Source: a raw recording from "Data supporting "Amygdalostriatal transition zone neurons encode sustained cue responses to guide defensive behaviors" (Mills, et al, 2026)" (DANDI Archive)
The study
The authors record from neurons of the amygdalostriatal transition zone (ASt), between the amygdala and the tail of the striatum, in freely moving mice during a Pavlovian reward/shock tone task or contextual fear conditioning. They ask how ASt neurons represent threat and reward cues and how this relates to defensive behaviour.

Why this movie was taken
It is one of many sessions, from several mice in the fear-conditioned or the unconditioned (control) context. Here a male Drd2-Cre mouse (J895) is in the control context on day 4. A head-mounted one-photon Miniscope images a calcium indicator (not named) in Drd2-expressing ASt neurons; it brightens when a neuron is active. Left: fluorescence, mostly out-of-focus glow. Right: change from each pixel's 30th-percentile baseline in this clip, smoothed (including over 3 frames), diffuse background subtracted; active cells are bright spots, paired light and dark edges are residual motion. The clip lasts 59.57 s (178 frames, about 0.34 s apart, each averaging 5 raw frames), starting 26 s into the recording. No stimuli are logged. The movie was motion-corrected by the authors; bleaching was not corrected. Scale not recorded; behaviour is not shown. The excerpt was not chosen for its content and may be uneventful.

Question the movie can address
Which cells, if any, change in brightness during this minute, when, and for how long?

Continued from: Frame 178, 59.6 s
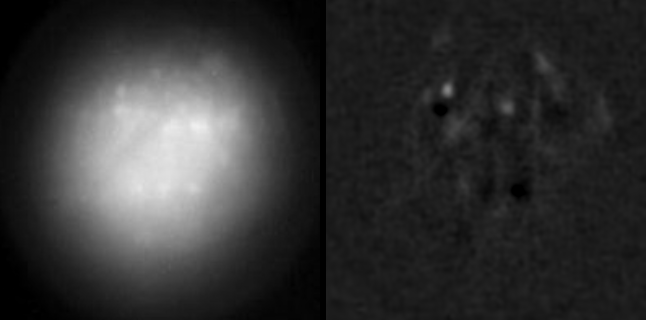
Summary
In striatum, D2-expressing cells stay nearly silent until convergent excitation makes them fire, and calcium transients seen through a Miniscope probably report bursts rather than single spikes [PMC9643681]. Spikes admit calcium, the indicator brightens, and clearance dims it. Here a few ASt Drd2 neurons were active at any moment, and the active set kept changing. Early on, the upper-left and lower-right cells dominated: the former stayed elevated to about 25 s, while the latter rose again from 6 s and 18.5 s and then faded until about 40 s. Sources at the right and upper margin and the lower-right cell's neighbour rose in the first 4 s, a central cell at 10–13 s and an upper-left partner at 19.5–21 s. From 27 to 35 s, activity passed to an upper-central cell, another upper-left cell and, again, the lower-right cell's neighbour. An upper-right cell rose over 37–41 s, and a cell outside the upper-left cluster appeared at 42–43 s as tissue movement exposed a vessel's shadow. The final two active cells (51–59.6 s) are the upper-central cell and the upper-left cell of 32 s firing again. Input timing and spike counts remain unknown.

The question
The movie answers partly. About ten compact sources changed convincingly and a few blurred or weak ones probably did. Most climbed over 1–3 s and took about 4–7 s to lose half their signal; the upper-left cell took about 16 s. The 0.0 and 13.1 s frames show sustained upper-left and lower-right activity, with the lowest cell nearly gone and the central cell active by 13.1 s. At 33.7 s the upper-central, second upper-left and lower-right neighbour cells are bright. By 59.6 s two cells remain clearly elevated, while the original upper-left and lower-right cells lie below baseline. Motion, clear at 42.4 s, smoothing, saturation, and a slow fall of about 8% in overall glow limit onset and duration estimates, and the indicator is unnamed. No link to threat can be tested.

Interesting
1. Signals outlasted their rises several-fold in nearly every cell. The median time to half-decay was about 6 s here, about 3 s in the same mouse's fear-context recording, and 1–2 s in two other control mice. A slow indicator or strong calcium buffering in this mouse could explain it, so long signals need not mean long firing; the difference within one mouse suggests firing or movement also matters. Confidence is moderate. Test by comparing decay after isolated, evoked spikes across these mice.

2. The two dominant early cells ended below baseline. Each baseline is a low percentile of the cell's own minute, so any cell that declines through the clip must end below it; the darkness shows quiet relative to before, not inhibition. Bleaching or displacement could add to it. Test with longer, bleaching-corrected recordings and a calcium-independent reference fluorophore.

3. The upper-central cell rose before the second upper-left cell in both episodes, by about 3 and 1.4 s. Shared ensemble input is possible but weakly supported: in the same mouse's other recording, the upper-central site brightened near 16 and 36 s with little response at the upper-left site. Neither is there support for inhibition between the lower-right cell and its neighbour: the former was already fading, and its fall did not steepen when the neighbour rose at 31–35 s. Test the lags across full sessions against shuffled traces and head acceleration.

